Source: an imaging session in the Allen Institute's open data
# A motor cortex neuron earns water with little sign of learning, while many neighbours follow the tongue

For half an hour, one neuron in a mouse's motor cortex controlled a water spout. It brought the spout within reach on 91% of trials. Its activity climbed before each success, and that climb grew over the session more steeply than in all but three of the 754 cells around it. This looks like a neuron being trained.

It probably was not. The task was so lenient that the neuron's resting activity would have earned nearly the same score, and when the spout was made four times slower the cell did not compensate. Meanwhile the surrounding circuit was occupied with something else. It barely marked the start of a trial or the spout's arrival. It became active about a fifth of a second before the tongue touched the spout, even when the mouse left the spout waiting for seconds. This licking response did grow, by about two thirds in the fibres between the cells, although the rewards were enlarged over the same period.

## The circuit and the task

Excitatory neurons in layer 2/3 of motor cortex combine sensory, thalamic and local input and pass the result to deeper output layers and other areas. A brain-computer interface tests how finely reward can shape them, because the experimenter decides which cell matters. In published work with this task, mice raised the chosen neuron's activity about twofold on average within 40 trials, while most neighbours changed little (Daie and colleagues, 2026, preprint).

The mouse here was a water-restricted female, five and a half months old. Her excitatory neurons expressed the calcium indicator GCaMP6m and a light-gated channel, which was not deliberately stimulated. A two-photon microscope followed 755 cells in one plane of primary motor cortex, 150 µm deep and about 0.7 mm across, at 30 frames per second. It also recorded the neuropil, the mesh of axons and dendrites between cell bodies. Activity is given as percentage change in brightness, an indirect and slow measure of firing.

After 88 seconds of rest, the task began. A tone opened each trial. Whenever the chosen cell, the conditioned neuron, was brighter than a fixed threshold, a motorised spout (the port) stepped toward the mouth, faster for a brighter cell. If the port arrived within ten seconds, the first lick released water. After drinking, the mouse had to wait until the neuron fell quiet, and the next tone came two seconds later. The results cover 124 trials and 28 minutes, up to a brief loss of the imaging signal.

Two settings changed along the way. Between trials 14 and 28, the gain was lowered in four steps, until the same brightness moved the port only a quarter as fast. The reward also grew: the water valve opened for 0.3 seconds from the second trial, 0.4 seconds after nine minutes and 0.5 seconds after twenty.

## 1. The conditioned neuron did not rise to a harder task

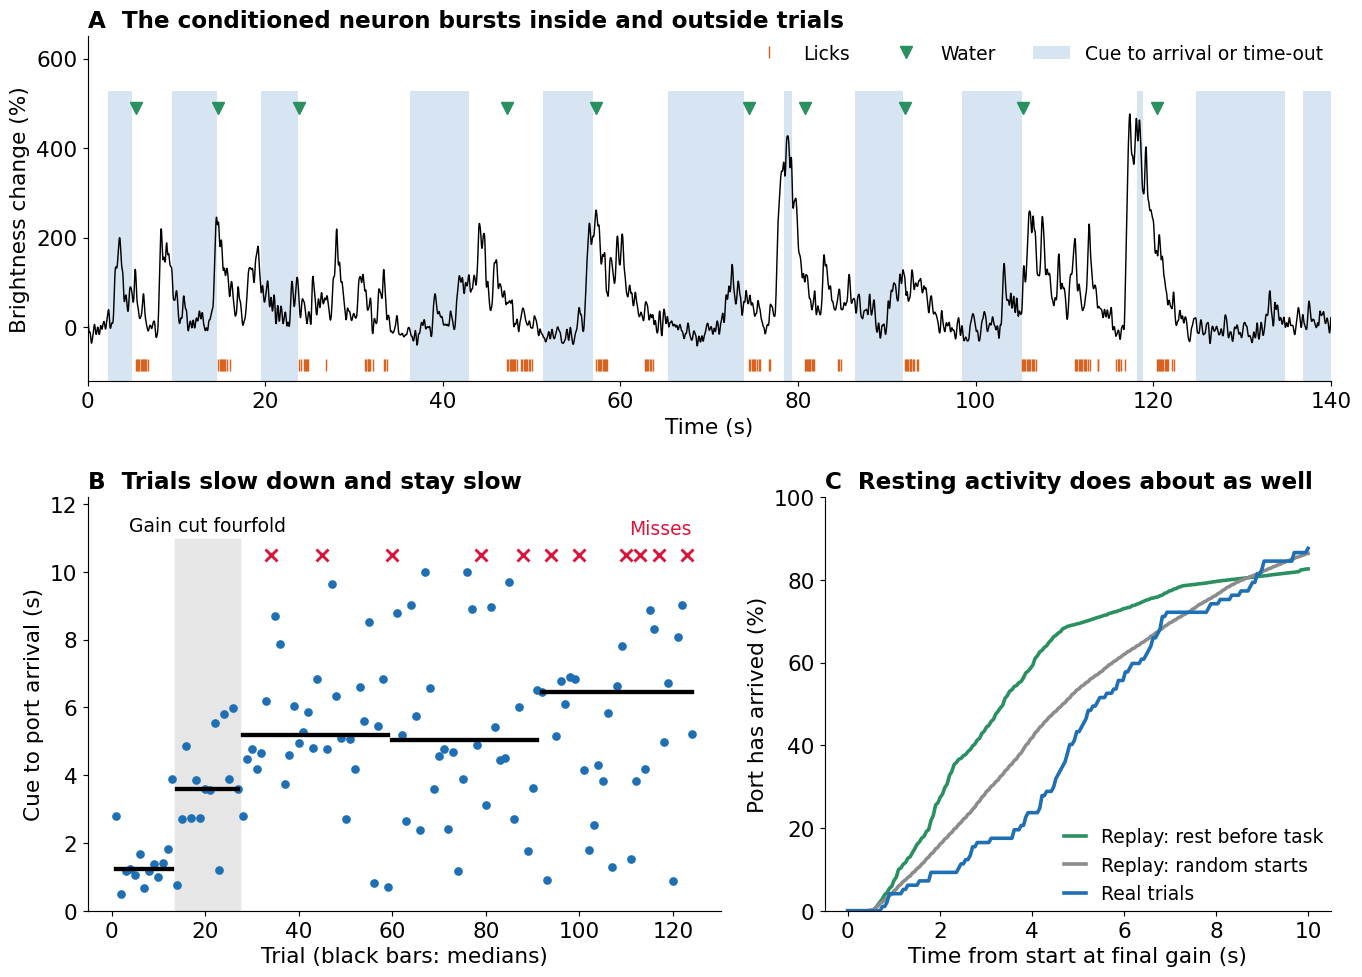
The conditioned neuron was unusually busy, as expected from a protocol that picks active cells with weak responses to the tone. It produced about nine calcium events per minute, a rate that only 12 other cells exceeded. Its 158 large bursts typically raised its brightness by about 250% and lasted 1.5 seconds. They came during trials, after rewards and between trials (panel A).

At the starting gain, the port arrived a median of 1.2 seconds after the tone, and all 13 trials succeeded. At the final gain it took 5.4 seconds, counting misses as the slowest trials, and 86 of 97 trials succeeded. Travel time thus grew roughly in proportion to the cut, and it never recovered (panel B). Successive thirds of the hard period gave medians of 5.2, 5.0 and 6.5 seconds.

The neuron's brightness predicts the real arrival times almost exactly (correlation 0.99), so one can ask how any other stretch of its activity would have performed. At the final gain, activity from the rest period would have succeeded 83% of the time. Task activity replayed from random moments, ignoring the tone, would have succeeded 87% of the time. The real figure was 89% (panel C). Real trials were in fact slower to get going, probably because they usually began soon after an enforced quiet spell. The tone itself brought no detectable rise in the cell's activity.

The tissue dimmed by about 11% during the session, which worked against the mouse. If the cell faded like its surroundings, removing that dimming gives travel times of 4.4, 4.1 and 4.2 seconds across the hard period. Dimming can explain the late slowing, but it conceals no clear improvement.

The simplest explanation is that the task stayed easy. The threshold lay near the cell's baseline, and the cell exceeded it for 81% of the rest period. Even with every burst trimmed to a 50% rise, about three quarters of the hard trials would have succeeded. A threshold at the resting median, as in the published protocol, would have cut success to under 60%. A neuron that delivers water nine times in ten without changing gives reinforcement little to work on.

## 2. The task's rules can explain the appearance of learning

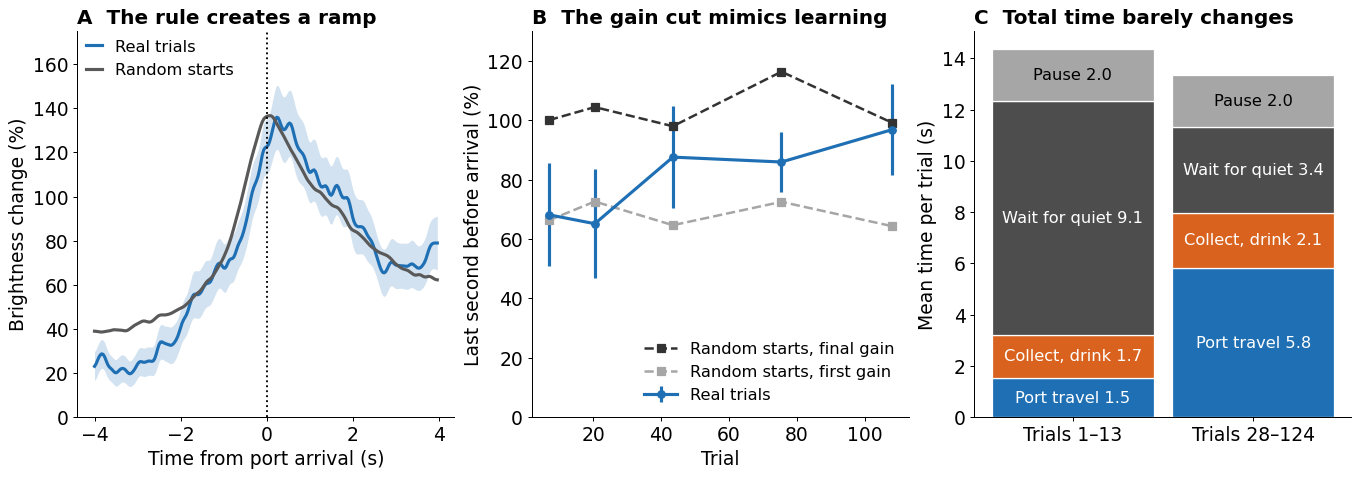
On average, the conditioned neuron ramped up over the two seconds before the port arrived. The ramp resembles a motor command, but the port can only arrive when the cell has just been active. Imaginary trials started at random moments give much the same ramp (panel A). In the last half second it reached 123% in imaginary trials and 106% in real ones.

The growth of the ramp probably has a similar source. Activity in the last second before arrival rose from 68% in the first 13 trials to 97% in the last 33. The trend was modest (rank correlation 0.20, p = 0.03), though it was the fourth steepest in the field. At high gain, small fluctuations finish a trial. At low gain, a trial more often lasts until a large burst comes along, so arrivals increasingly pick out large bursts.

With the gain held constant and random starts, the growth disappears (panel B). At the first gain, activity before imaginary arrivals was 66% early and 64% late. At the final gain it was 100% early and 99% late. Real trials moved from the lower level toward the upper one.

Fixed-gain replays that start at the actual tones keep much of the rise, from 84% to 104% (p = 0.05). That remainder vanishes when the dimming is removed, presumably because a dimmer cell also needs a larger burst to finish a trial. The cell's activity in the first three seconds of a trial showed no trend, and its overall activity did not increase. A small learned change remains possible, and none of this questions learning in other sessions.

## 3. The neuron's activity both earned and delayed water

Although the port became four times slower, rewards came almost as often: 4.2 per minute at the first gain and 4.0 at the last.

The reason is that the neuron also had to fall quiet before a new trial could start. Early on it was above threshold 88% of the time, and the mouse spent an average of 9.1 seconds per trial waiting for it, against 1.5 seconds waiting for the port. Later, the wait for quiet shrank to 3.4 seconds while travel grew to 5.8 (panel C above). The longest wait was 35 seconds. These waits filled about 30% of the session and held 38% of the neuron's large bursts, which there could only postpone the next reward.

The shorter waits might suggest that the mouse learned to silence the cell. Dimming is a sufficient explanation, because a fading cell drops below a fixed threshold more easily. The recorded brightness predicts waits after reward of 8.8 seconds early and 4.1 seconds late, close to those observed. With the dimming removed, it predicts 7.6 and 7.2 seconds.

A general increase in this neuron's firing would therefore have shortened one wait and lengthened the other. Only well-timed firing would have paid clearly. It is a guess, but this weak incentive, together with rewards that stayed frequent and grew larger, may be why the cell did not adapt.

## 4. The surrounding circuit followed the lick, not the port's arrival

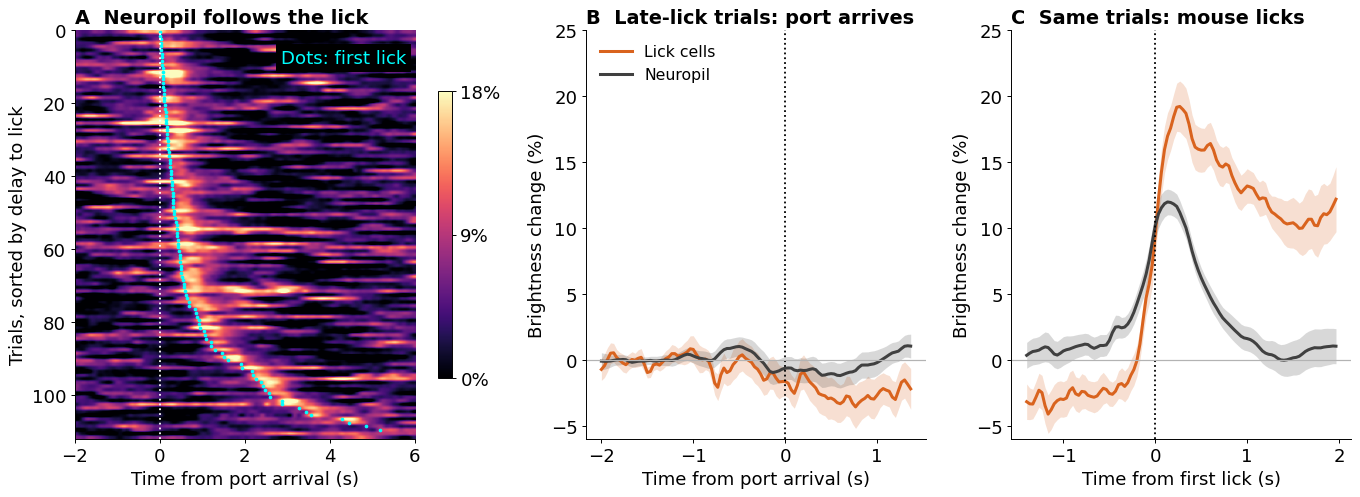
The dominant event in the field was the start of licking. In the second after the rewarded lick, 157 of the other 754 cells (21%) became more active than randomly shifted timing would allow, and 33 (4%) became less active. Some of that rise could be neuropil light leaking into cell bodies. Under a deliberately severe correction for it, 105 cells (14%) still rose, and about as many fell. By comparison, only nine cells increased their activity at the tone and the port withdrawal that accompanied it.

Port arrival and licking usually came close together, a median of 0.4 seconds apart. On 23 trials, however, the mouse let the port stand for more than 1.5 seconds, and once for almost 12. These trials separate the opportunity from the act. The neuropil's burst moved with the lick, however late it came (panel A).

The cell bodies did the same. A group of 95 lick cells, identified only from the prompt trials, changed by −3% when the port arrived on the late trials. They rose by 16% when the mouse finally licked (panels B and C). No single cell responded significantly to arrival alone, although 23 trials would miss weak responses.

The mouse does not seem to have been licking and missing during these delays. Licking displaced the brain by about a micrometre, and that signature was absent just after the port arrived on late trials. Nor does sideways displacement readily explain the burst, though movement in depth was not measured. The neuropil brightened around every cell in the field, peaked a quarter of a second after the displacement did, and still rose by 7.6% on the 42 licks with little sideways movement, against 9.3% overall.

This patch of cortex therefore reflects what the animal does more than what has become available. Mouse motor cortex contains a tongue and jaw region whose neurons encode licking (Mayrhofer and colleagues, 2019). The present field could share input with that region, or it could represent movements of the face and forelimbs that accompany drinking.

## 5. The burst began just before contact and did not need new water

The neuropil reached a fifth of its peak about 0.3 seconds before the tongue touched the port, and the lick cells about 0.2 seconds before. The brain began to shift, presumably with the jaw, about 0.1 seconds before contact. Twenty-five cells were already significantly active in the last 0.3 seconds, eight of them under the severe neuropil correction. Between 0.7 and 0.3 seconds before contact, only one cell other than the conditioned neuron was. Even before licks that came seconds late, there was no long build-up.

The neuropil peaked at about 10%, some 0.2 seconds after contact. Its steep fall was partly an artefact: as the water valve shut, the field darkened by about 3% within a frame or two, too fast for the indicator. Allowing for this, the burst halved 0.7 to 0.9 seconds after contact, shortly before licking slowed. The lick cells took more than two seconds to fall by half, probably reflecting both slower calcium clearance in cell bodies and continued firing.

The mouse also began 78 later bouts of licking that released no new water, though they may have gathered leftovers. These recruited largely the same cells: response sizes across the population correlated at 0.78 between the two kinds of bout. The unrewarded neuropil burst was smaller, 5.3% against 9.0%. Those bouts were shorter, followed briefer pauses and came mostly early in the session, and allowing for this left a gap of about 2.5 percentage points. The valve artefact is as large, so the gap is not good evidence of a response to water.

Activity that precedes contact and recurs without new water cannot be only a response to taste or reward. A motor command, or a copy of one made elsewhere, is the likely source, joined after contact by touch.

## 6. The lick response grew, and so did the reward

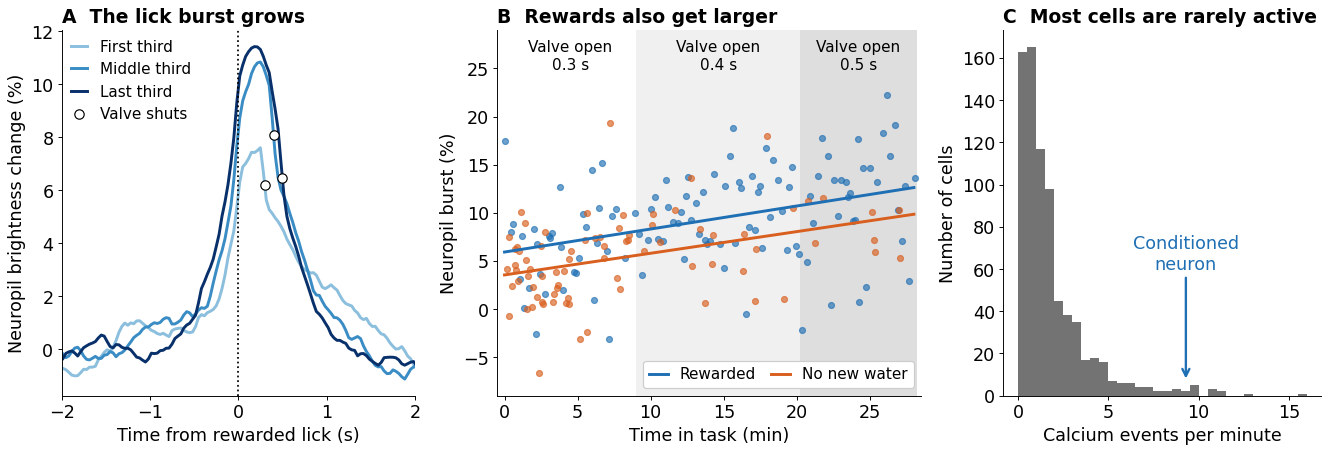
The neuropil burst at the rewarded lick averaged 6.7% in the first third of the session, 10.1% in the middle and 11.0% in the last (panel A; rank correlation with time 0.39, p < 0.001). The lick cells' response grew from 11% to 15%. The neuropil burst at unrewarded bouts grew as well, from 4.1% to 8.1%, although only ten such bouts fell in the last third (panel B).

Uniform dimming cannot produce this, but waning background activity could contribute: the neuropil's brightness before the lick fell by 8%, and its peak by only 4%. Behaviour also changed. The mouse made 6.8 licks in the first second of drinking early on and 7.7 later, and the brain moved more. Yet the trend kept nearly its full size after allowing for lick count, brain displacement, the preceding pause and the delay in collecting water.

The growth was uneven across cells. Only 57% of the lick cells increased their response. The pattern of responses in the first third correlated at 0.48 with that in the last, compared with 0.80 for similar numbers of interleaved trials. Some cells seem to have gained a role and others to have lost one, although a slow shift of focus could contribute.

The cause is unknown, because reward size rose too closely with time for their effects to be separated (panel B). Neither tasting more water nor the valve can be the whole explanation, since the neuropil's rise just before contact also doubled. But a mouse expecting more water may have reached for it more vigorously. Alternatively, as the port became slower, she may have passed from near-continuous engagement to stillness broken by abrupt movements. Stronger synapses are possible, but nothing here requires them.

## 7. Sparse, nearly independent cells carried a dependable signal

The median cell produced 1.2 detectable calcium events per minute, and 44% produced fewer than one (panel C above). A typical event raised brightness by about 80% and lasted 1.1 seconds at half height. The busiest tenth of the cells supplied 36% of all events. These counts probably miss most single spikes, and they omit cells that never became active.

Even licking recruited few cells strongly on any one occasion. About 38 cells had an event in the 1.3 seconds after a rewarded lick, against 28 in an equal period beforehand. The median lick cell had one on just 9% of rewards, and brightened at all on 63%, where chance would give half. Yet the pooled signal of the lick cells rose on 98% of rewards, and the neuropil on 96%. Neuropil is also more reliable than neighbouring cell bodies in visual cortex (Lee and colleagues, 2017), probably because it sums so many fibres. Lick cells were scattered among the rest, no closer to each other than chance would place them.

Pairs of cells shared little activity. Their correlation averaged 0.02 at 30 to 60 µm apart and 0.01 beyond 400 µm. The conditioned neuron was no exception: its median correlation with other cells was 0.01 and its strongest was 0.24. Together, all cells more than 50 µm away predicted 12% of its variance in held-out periods. Simultaneous neuropil activity, licking and brain movement predicted 1%.

A plausible mechanism is widespread excitation held in check by local inhibition, so that a different few cells burst each time. The conditioned neuron's bursts seem to depend mostly on inputs, or on properties of its own, that its visible neighbours do not share. If so, the mouse had no obvious handle on it through licking or through raising the activity of the whole area.

## What this session can and cannot say

These are observations from one plane, in one mouse, on one day. The mouse's earlier training is unknown, and the rest period was short. No pupil, eye or body measurements were available, so arousal and unseen movements remain candidates for both the conditioned neuron's bursts and the growing lick response. Nothing here shows that the lick cells cause licking.

Within those limits, two signals coexisted in the same patch of cortex and had little to do with each other. One busy neuron moved the port with activity much like its resting activity. A scattered fifth of its neighbours marked the moment the mouse went for the water, and did so more strongly as the session went on and the rewards grew.

